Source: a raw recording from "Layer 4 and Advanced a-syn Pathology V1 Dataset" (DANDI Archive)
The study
Alpha-synuclein preformed fibrils, which seed Lewy-like aggregates, were injected into mouse primary visual cortex (V1). Neuronal calcium was then imaged in vivo, in layer 4 at 3-6 months after injection and, in a different mouse line, at a later stage of pathology.

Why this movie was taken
It is one of many runs, made to follow V1 activity; nobody chose it for what it shows. It is a spontaneous activity run in a live Scnn1a-Cre:GCaMP8s mouse at 6 months. The file does not say whether this mouse received fibrils or was a control. GCaMP8s, mainly in layer 4 excitatory neurons, brightens when they fire; it does not label aggregates. Left: two-photon fluorescence, fixed contrast. Right: dF/F in the same field, against each pixel's 30th percentile in this clip, black 0% to white +95%; fine speckle is noise and embossed edges are tissue motion. Raw frames 2237-2836 of 3000, taken at 10 Hz, are averaged in fours: 150 frames, 0.4 s apart, 0 to 59.6 s from the clip start. Averaging hides faster timing. Frames were rigidly aligned (shifts up to 3 px) and smoothed; bleaching was not corrected. Scale is not recorded; the picture may be rotated or mirrored.

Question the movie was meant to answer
Which cells in this field change in calcium signal during a spontaneous run, when, how often, and separately or together?

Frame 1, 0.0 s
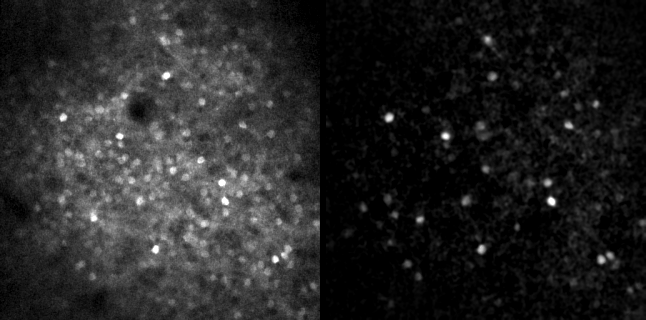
The tissue is primary visual cortex in a living mouse, where layer 4 excitatory neurons receive thalamic input and pass activity on through local circuits. When these cells fire, calcium enters through voltage-gated channels and GCaMP8s brightens, then dims as calcium is pumped out and buffered. Many small, round somata are packed into a fluorescent background that probably comes from their dendrites, axons and out-of-focus cells. The round dark gap among them is probably a blood vessel, which lacks indicator. With no stimulus set by the experimenter, the run asks which neurons become active, and whether they do so alone or together. Alpha-synuclein aggregates could alter that activity, but this mouse's treatment is unknown and aggregates are not labelled.

At the start, activity is sparse. Roughly a dozen or two neurons, scattered among many quiet ones, stand clearly above their own low-signal level, a handful strongly. Two neighbours near one edge are raised together, though one frame cannot show whether they are coupled. Some bright somata show little dF/F, so their resting fluorescence is high, perhaps from more indicator or persistently raised calcium. Cells already elevated may have fired before the clip began, so their onset times are unknown.

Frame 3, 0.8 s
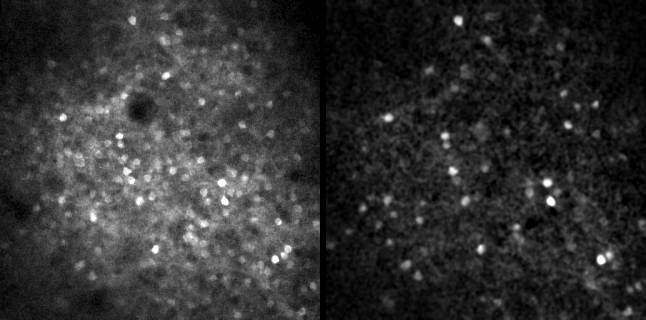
New neurons start firing while others decline, so the active set is changing cell by cell. A neuron below the vessel, near baseline at first, rises by 0.4 s and more by 0.8 s, a climb that suggests continued spiking or a burst spread over both averages. A cell near the top of the field is quiet until 0.8 s, then jumps, so these two onsets are staggered. Several already raised cells, including the strong one just below the vessel, dim slightly over the same interval, as expected when calcium is cleared faster than new spikes bring it in.

The two raised neighbours near the edge both brighten by 0.8 s, so they do not diverge here, although two cells rising on a rising background say little about coupling. The signal between somata climbs in every quarter of the field, from about 2% to 13% above its low-signal level. This is probably neuropil activity, from many dendrites and axons sharing input: in V1 layer 2/3, neuropil fluctuations stay coherent over at least 200 µm (PMC5519560). A focus shift could contribute, but the resolved somata stay in register.

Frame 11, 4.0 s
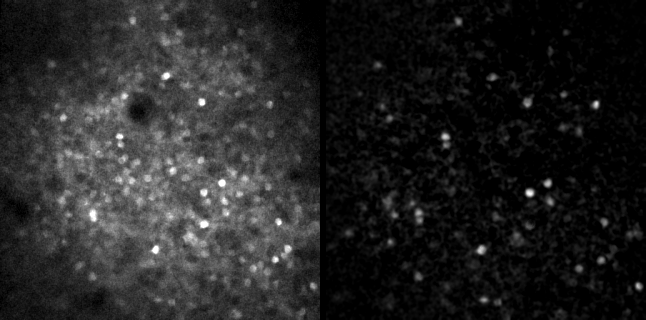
Firing passes among neighbouring neurons without locking them together. In a cluster of three somata, the two already raised stay strong at first, while the third jumps between 0.8 and 1.2 s. It remains high at 4.0 s as the other two fade, one earlier than the other. Such long elevations suggest repeated spiking, since GCaMP8s typically dims within about a second of isolated spikes. Shared input with different thresholds is possible, but three cells cannot establish it.

A neuron below the vessel dims by 2.0 s, climbs to a new peak at 2.8 s, then falls, probably reflecting two bouts of firing. The brighter cell of the edge pair outlasts its partner before declining.

The second peak comes with a field-wide rise: signal between somata falls to about 4% by 1.6 s, reaches about 14% at 2.8 s and is back near 1% at 4.0 s, and several scattered cells start or strengthen around 2.8 to 3.2 s. The network therefore already alternates between individual firing and brief shared rises.

One soma below the trio brightens around 2.8 s, yet its dF/F moves only from below zero to near baseline. Its 30th-percentile reference is therefore high, so dF/F understates its activity.

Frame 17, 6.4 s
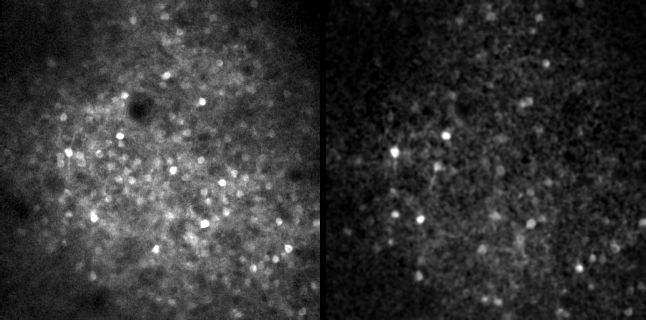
Another collective bout begins near 6.0 s after about two seconds of mostly individual activity, similar in size to the field-wide rises at 0.8 and 2.8 s. Signal between somata rises across much of the field, to about 9% at 6.0 s and 16% at 6.4 s, while several separated neurons brighten. One near the upper edge and one in the lower field jump by 6.0 s, whereas a cell to the side of the vessel is only half-risen then and becomes one of the strongest at 6.4 s. Shared input or a change in brain state could recruit them with different delays. Thin processes, probably dendrites, appear beside some somata, consistent with dendritic calcium entry, but a focus shift could also expose them.

Recruitment remains selective. The soma just below the vessel brightens again while its touching neighbour fades; in another close pair, one cell climbs from 5.6 s as its partner dims. The earlier trio stays low, and a lower neuron, steadily active through 5.6 s, dips as the bout peaks, from about 78% to 52% dF/F, so the network is not firing as a block.

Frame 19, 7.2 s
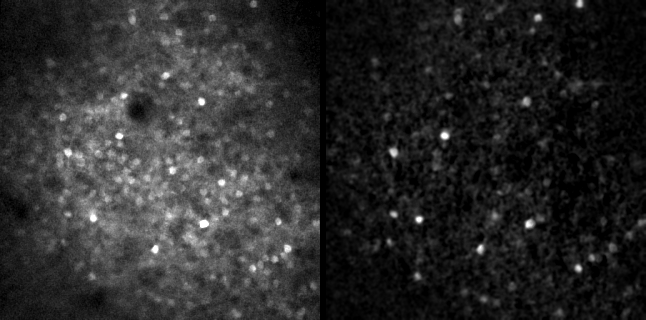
The collective bout breaks up into separate cell trajectories. Signal between the somata falls across much of the field by 7.2 s, and the thin processes fade with it, as expected if shared input ends and calcium clears quickly from fine dendrites, whose surface is large for their volume. A focus shift could dim both too, but it would not easily explain why some somata keep brightening.

Two neurons in the lower field climb through 6.8 s to 7.2 s, so they probably continue to spike after the shared phase. A close neighbour of one of them rises at 6.8 s and dims by 7.2 s while its partner still climbs. At the upper edge, one cell is faint at 6.8 s and strong at 7.2 s, a late onset.

The strong cell that joined at 6.4 s now declines, whereas the soma just below the vessel stays high, suggesting sustained firing. The bout therefore overlaps individual activity rather than resetting it.

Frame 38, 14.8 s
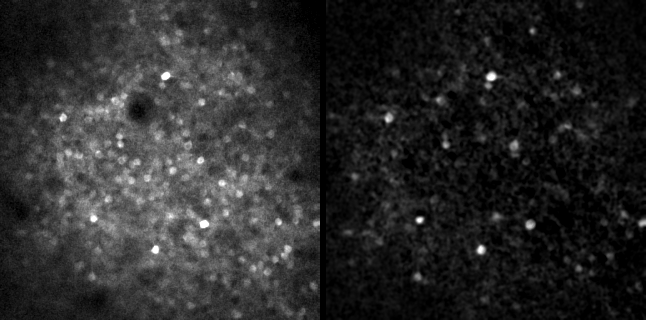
Another collective bout recruits a string of neighbouring neurons beside and below the vessel. A soma at the vessel margin and a neuron on the vessel's other side climb together from 8.8 s and are both strong by 9.2 s, which fits shared input. By 9.6 s the soma just below the vessel, its touching neighbour and two cells beyond are also elevated, and signal between somata peaks near 10.0 s at about 14%. The soma just below the vessel and, weakly, the two farther cells were already raised at 8.4 s, so shared input probably adds to ongoing firing. The group fades unevenly from 11.2 to 13.6 s, as does the background. A focus shift could contribute to the background change, but not to this ordering.

Above the vessel, a close pair takes separate paths. The lower cell jumps first, at 8.0 s, with its partner rising only weakly in the same frame, then dims; the partner climbs slowly and is strong by 11.2 s. Both are bright at 12.4 and 13.6 s, but only the partner stays strong at 14.8 s. Proximity therefore allows overlap without fixed order.

Three lower-field neurons stay elevated throughout, suggesting repeated firing through and beyond the bout.

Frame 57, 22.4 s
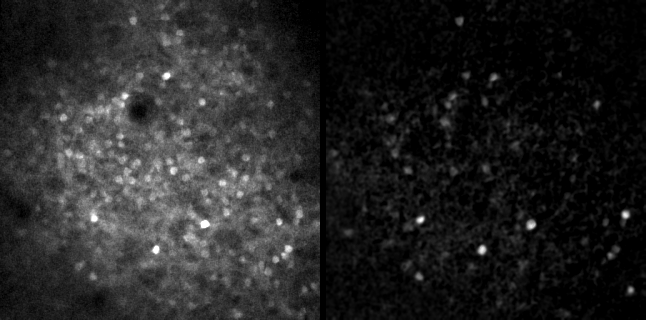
Firing now passes mainly through separate neurons, and the one clearly shared onset is small. At 17.2 to 17.6 s a lower-field soma, a cell near the lower-field edge and another toward the top jump together, with a modest rise in signal between somata. They then decay at different rates, halving in about 0.6 to 1.5 s. The resolved somata shift slightly at 17.6 to 18.0 s, but the decay outlasts that shift, so a brief shared burst is more likely than a focus change.

The upper cell of the pair above the vessel stays strong to 19.6 s, then fades by 20.8 s, so it probably spiked repeatedly for many seconds. A soma at the vessel margin jumps at 19.6 s, stays strong at 20.0 s and is dimmer at 21.2 s, while a small group just beyond it stays modestly raised.

Of the three persistently elevated lower-field neurons, one dims at 20.0 and 21.2 s and recovers by 22.4 s, while the other two stay strong. Their prolonged activity is therefore not shared in lockstep.

Signal between somata falls across the field at 20.8 to 21.2 s. Reduced shared input or a focus shift could explain that drop; yet a cell near the edge climbs from 20.0 to 22.0 s.

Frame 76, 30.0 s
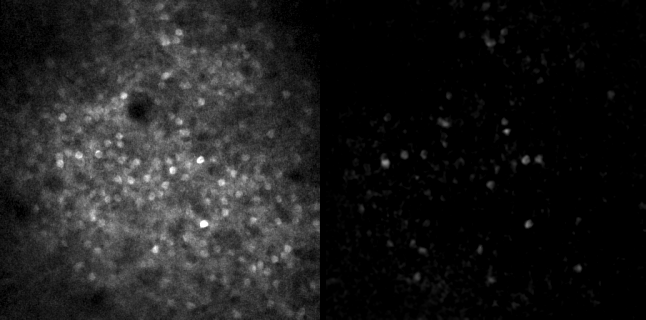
The network falls into its quietest phase so far, then a different set of neurons begins to rise. The three persistently active lower-field neurons leave separately: the one that had just recovered fades by 24.8 s, another stays strong through 26.4 s and is weak by 30.0 s, and the third lasts longest, still moderately raised at 30.0 s. Their long firing therefore seems to end cell by cell.

Near the edge on the vessel's side, a neuron at baseline through 26.0 s is strong at 26.4 s, when few others join it, then fades slowly. That suggests a burst followed by weaker spiking. Two neighbours rise faintly at 28.8 s and more clearly at 30.0 s, as does a close pair across the field, perhaps the start of partly shared recruitment.

Signal between somata drops steeply by 27.6 s and bottoms out near 28.4 s, probably as shared input falls. Somatic dF/F dips with it, so a focus or brightness change could exaggerate both this lull and the rebound.

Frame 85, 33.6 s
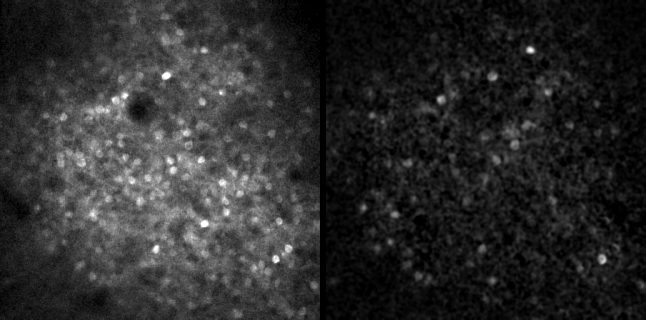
The lull persists before a new, differently composed active phase begins. Most cells rising at 30.0 s fade by 31.2 s, when almost none stands clearly above its surroundings, so what I suggested might be partly shared recruitment did not build. In the close pair across the field, one soma outlasts its partner, while the neuron near the edge on the vessel's side stays strong at 30.4 s and then drops.

A neuron near the top starts to fire at 31.6 s, while signal between somata is still low, and is strong at 32.0 s as that signal rises broadly. It stays high through 32.8 s as the background falls again, so its firing neither waits for nor ends with the shared rise. By 33.6 s the background is up once more. A soma at the vessel margin, another above the vessel, a loose group below it and a lower-field cell now stand out, though most were quiet at 32.8 s.

Arousal or movement could drive such staggered recruitment. Several lower-field cells, two of them long active earlier, were lost together around 30.4 to 31.6 s and return in a single frame at 32.0 s, when the frames also shift, so a focus change probably exaggerates that step.

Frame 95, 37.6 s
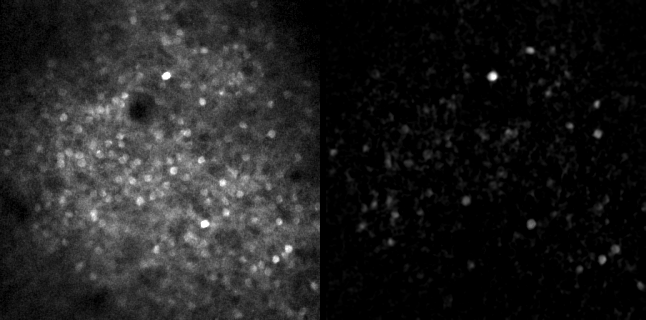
The active phase that began near 33.6 s continues as overlapping bursts, then a collective rise that peaks at 36.8 s and collapses by 37.6 s. The loose group below the vessel largely fades by 34.4 s, as another soma farther to the side fires strongly through 34.8 s and dims by 35.6 s. Signal between somata then builds through 36.8 s, to about 14%. Two lower-field cells join by 35.6 s, and two near neighbours across the field jump together by 36.4 s, though one fades faster.

An edge cell strong at 33.6 s dims by 35.6 s and rebounds with the bout, suggesting renewed firing. The neuron near the top changes little during the bout and drops only as it collapses, so recruitment is again selective. The vessel stays dark at 36.8 s, favouring neuropil activity over uniform brightening.

At 37.6 s the soma above the vessel is brightest despite the collapsing background, so it probably keeps spiking. Tissue motion may exaggerate that collapse, but not explain this opposite change.

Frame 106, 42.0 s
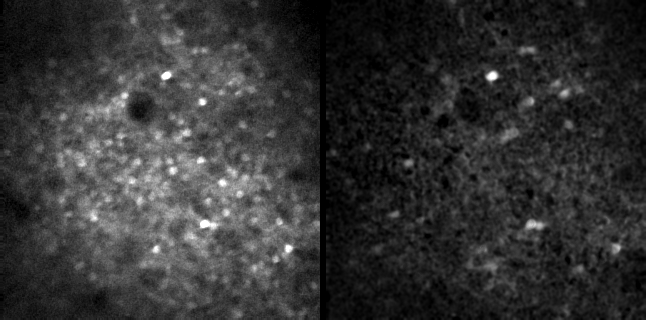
Two well-separated neurons keep firing on their own as the collective bout ends, so sustained activity here does not need a field-wide rise. The soma above the vessel stays strong at every sampled time, and one lower-field soma, moderate at 37.6 s, brightens by 38.4 s and holds through 41.2 s while the signal around it is low. That probably means repeated spiking, though unusually slow calcium clearance could contribute.

Other activity is shorter. In the pair near the lower edge, one cell fades by 39.2 s and its partner wanes more slowly. Several somata beside and below the vessel rise briefly around 39.2 s, but one outlasts the rest through 41.2 s. Two mid-field neighbours stand out only at 40.0 s.

At 42.0 s signal between somata jumps broadly and a second spot appears against the lower-field soma. A neighbour may have fired, but blurring and displaced edges point to tissue movement, so I would not yet call this a new bout.

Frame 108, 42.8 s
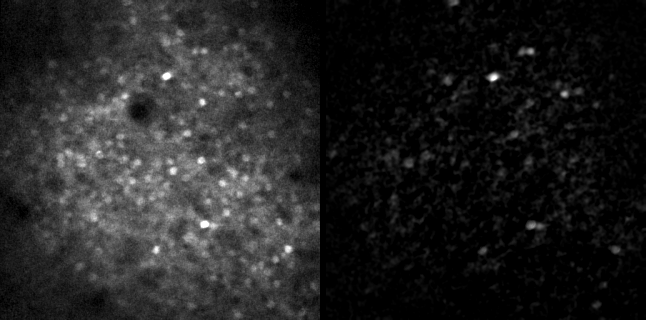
The brief field-wide rise at 42.0 s does not develop into a sustained collective bout. Signal between somata falls unevenly by 42.4 s and almost everywhere by 42.8 s, as smeared patches sharpen into round cells. Tissue movement or a focus change probably contributed much of the rise, though a short burst of shared input remains possible.

Selective firing continues beneath that change. The soma above the vessel stays strong throughout, probably still spiking, and two neighbours near the top also remain raised. The second spot beside the lower-field soma now looks more like a real neighbour: it exceeds the soma in dF/F at 42.4 s, then dims but stays distinct in the sharper frame at 42.8 s. A bright process is an alternative.

The edge cell in the lower field weakens. Another lower-field soma becomes distinct only at 42.8 s, but because it sharpens as the tissue settles, its firing onset is uncertain.

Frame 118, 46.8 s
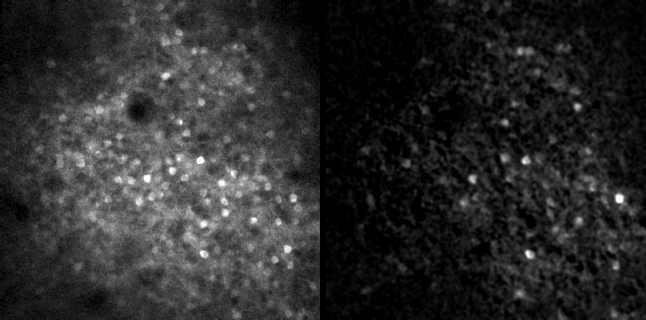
The network drops into another deep lull, then many neurons brighten abruptly, but the tissue also moves relative to the focal plane, so not every change here is a change in firing. The soma above the vessel falls from about 90% to 37% dF/F between 42.8 and 43.2 s and nears baseline by 45.6 s, probably the end of its long active period. A cell on the far side below the vessel, active before the movement, is bright again from 43.2 to 44.0 s and then fades. The spot beside the lower-field soma now separates into its own round body and outlasts it at 43.6 s, which supports a neighbouring cell rather than a process.

By 45.6 to 46.0 s almost all dF/F is gone, yet somata remain sharply resolved. Quieter spiking and less neuropil activity probably explain much of this.

At 46.4 s an edge cell, a lower-field cell and several mid-field somata rise together and are strong by 46.8 s, the largest group of onsets so far, while the earlier lower-field pair stays low. Shared input may have recruited them. However, the background rises mainly in the half of the field holding the edge cell, and the pattern of resolved somata no longer matches that before 42 s. A lasting change of depth probably brought some of these cells into view.

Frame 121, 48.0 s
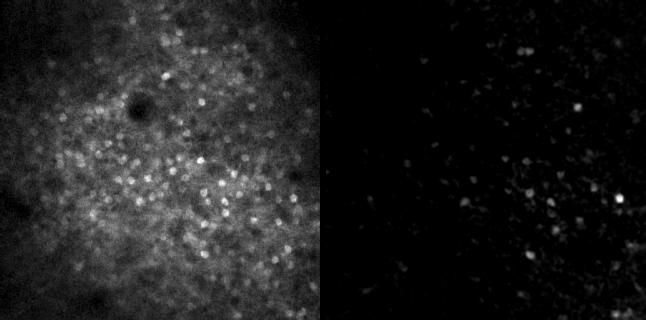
The burst of recruitment at 46.8 s largely breaks up within about a second, but not every raised cell follows. Two mid-field somata stay strong through 47.2 s, dim clearly by 47.6 s and are faint by 48.0 s. This staged fall resembles calcium clearance after a brief burst, so their activation was probably real rather than a product of the tissue movement. Signal between somata also falls steadily, probably as shared input wanes, although settling tissue or a focus change could add to it.

The edge cell remains the strongest throughout, suggesting continued spiking, while the lower-field soma declines more slowly than the mid-field pair. A neuron on the edge cell's side, toward the top, also stays raised.

Several weaker cells that stepped up at 46.4 to 46.8 s instead hold nearly level to 47.6 or 48.0 s, and the earlier pattern of resolved somata does not come back. Those cells may have been carried into the focal plane rather than recruited. Another soma near the mid-field group is indistinct until 47.6 s, then stands out at 48.0 s despite the falling background. Its late rise suggests separate firing.

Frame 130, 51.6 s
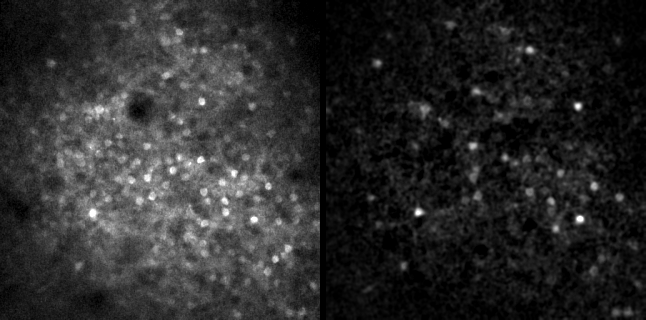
The network trades one set of active neurons for another, mostly cell by cell, before a broader rise begins. The edge cell that dominated at 48.0 s weakens from 49.2 s and stays modest, and the strong lower-field soma fades within about a second. The neuron on the edge cell's side, toward the top, instead stays strong from 48.8 s onward, probably through repeated spiking. Of two neighbours near the top, one drops out while the other is strong by 50.4 s.

Onsets are staggered. A cell beyond the vessel peaks near 49.2 s and then fades slowly, and a lower-field cell that had been moderately raised since 46.4 s peaks at 50.8 s. Two well-separated lower-field neurons are among the strongest by 51.6 s, but they get there separately: one climbs from 50.4 s, whereas the other, already modestly raised, jumps only at 51.2 s. A single shared input is therefore not needed to explain them.

Signal between somata rises at 48.8 s, falls by 49.6 s and rises again by 51.6 s, as cells beside and below the vessel join. This could be a new collective bout, but a focus change could contribute.

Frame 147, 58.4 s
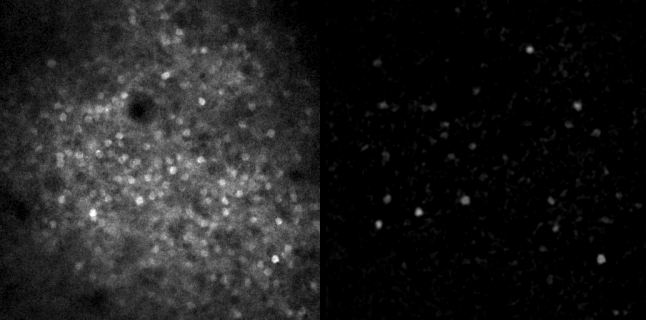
The rise that I suggested at 51.6 s might become a collective bout does not build: signal between somata falls by 52.8 s while individual neurons keep firing. The two strong lower-field cells now separate. One falls by half by 54.0 s and further by 55.6 s, whereas the other stays strong through 57.2 s, probably by repeated spiking, so any shared input did not set their duration. A neighbour of the fading cell outlasts it.

A modest field-wide rise returns around 55.2 to 56.0 s. A group at the vessel margin and a soma on the vessel's other side brighten briefly, while a soma below the vessel stays raised to about 57 s.

By 58.4 s much of the dF/F has fallen, including in the long-active cells. This is a shallower lull than those near 28 and 46 s, and a focus change could contribute. Against that fall, a lower-field neuron near the edge, faint at 57.2 s, and another across the field peak at 58.0 s and are still among the strongest at 58.4 s, so firing again passes to different cells.

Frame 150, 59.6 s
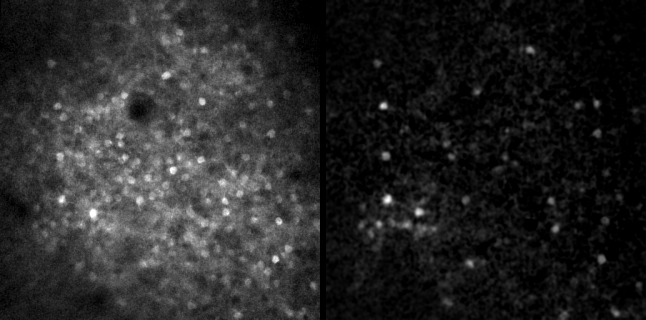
The network leaves the lull through separate cells rather than a strong collective bout. Three well-separated neurons along one side of the field rise together by 58.8 s, then diverge: the lowest keeps climbing to 59.6 s, the uppermost stays strong and the middle one dims. Shared input may have started them, with spiking continuing longest in the lowest. A mid-field neuron also jumps at 58.8 s and is fading by 59.6 s, suggesting a short burst, while the lower-field cells that stood out near both edges at 58.4 s hold near their levels. Another lower-field soma appears at 59.2 s.

Below the climbing cell, a diffuse band emerges at 59.2 s and strengthens by 59.6 s. Local neuropil or out-of-focus somata may be active there; the somata elsewhere stay in register across these frames, so tissue movement is less likely, though a slight depth change is possible.

Across this minute, neurons mostly fire in staggered, overlapping episodes, from about a second to many seconds, with occasional selective collective bouts. Without treatment status, this pattern cannot be attributed to alpha-synuclein pathology.

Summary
Layer 4 excitatory neurons in V1 receive thalamic and local input, and GCaMP8s reports the calcium that enters when they spike. Here a changing minority of cells was clearly active at any time. Signal between somata, probably neuropil, rose across the field at 0.8, 2.8, 6.4 and 9.6 to 10.4 s, each time by about 13 to 16%, then fell as some somata stayed bright. Around these rises most firing was individual and staggered. Three lower-field neurons remained active until about 25 to 30 s and faded separately.

After a lull with its lowest background near 28.4 s and almost no active cells by 31.6 s, different cells joined from 32 s, and a collective rise peaked at 36.8 s. The soma above the vessel outlasted it, staying strong to 42.8 s. A second deep lull at 45.6 to 46.0 s ended in abrupt recruitment at 46.4 to 46.8 s that partly broke up within about a second. The tissue moved between 42 and 46.4 s, and the pattern of resolved somata did not return, so the later frames probably sample a slightly different depth. Staggered firing followed, with a shallow lull near 58.4 s and a few separate cells active at 59.6 s.

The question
Largely. About 150 sites change, mostly in staggered, overlapping episodes. With local background subtracted, about 15 are clearly active at a time, from none in the lulls to about 35 near 1.2 s. Most sites show one to three episodes; the median episode lasts about 2.4 s and about one in eight exceeds 8 s. The active sets at 0.0, 7.2, 33.6, 46.8 and 59.6 s differ, though some cells recur: the soma just below the vessel is strong at both 0.0 and 7.2 s. Shared activity lies mainly in the signal between somata, at 0.8, 2.8, 6.4, 9.6 to 10.4 and 36.8 s. Between cells it is weak: before 42 s, mean pairwise correlation is about 0.04 once that signal is removed, small but above time-shuffled traces. Only the onsets at 46.4 and 46.8 s exceed the number expected by chance, and tissue movement affects those. Counts depend on the chosen threshold, 0.4 s averages merge events, the 30th-percentile reference hides part of the activity of persistently active cells, and one minute is short. Treatment is unknown, so no pathology effect can be tested.

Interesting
1. Some neurons stay elevated for many seconds, such as the lower-field three and the soma above the vessel. This could mean sustained spiking, or slow calcium clearance or buffering. Three cells that jumped together at 17.6 s halved in about 0.6 to 1.5 s, which favours sustained spiking, but other cells may clear calcium more slowly. I am confident of the duration, not of the cause. Targeted electrical recording during imaging would separate them.

2. One lower-field neuron dips as the field rises at 6.4 s, from about 78% to 52%, and recovers by 7.2 s as the field falls. Local inhibition or competing inputs could do this, but a chance pause fits too. I am confident of the dip and unsure of any link, since it is one event. Correlating motion-corrected, neuropil-subtracted traces with population activity over many bouts, against time-shuffled controls, would test it.

3. Both deep lulls are followed by largely different active sets. Arousal shifts could reset recruitment, but sets also turn over without a lull, and after 42 s the imaged tissue itself changed. Depth changes of a few micrometres can alter signals and their apparent link to running (PMC7318612). I am moderately sure of the first turnover and unsure of the second. Pupil and running records, plus a calcium-independent marker to track focus, would test it.

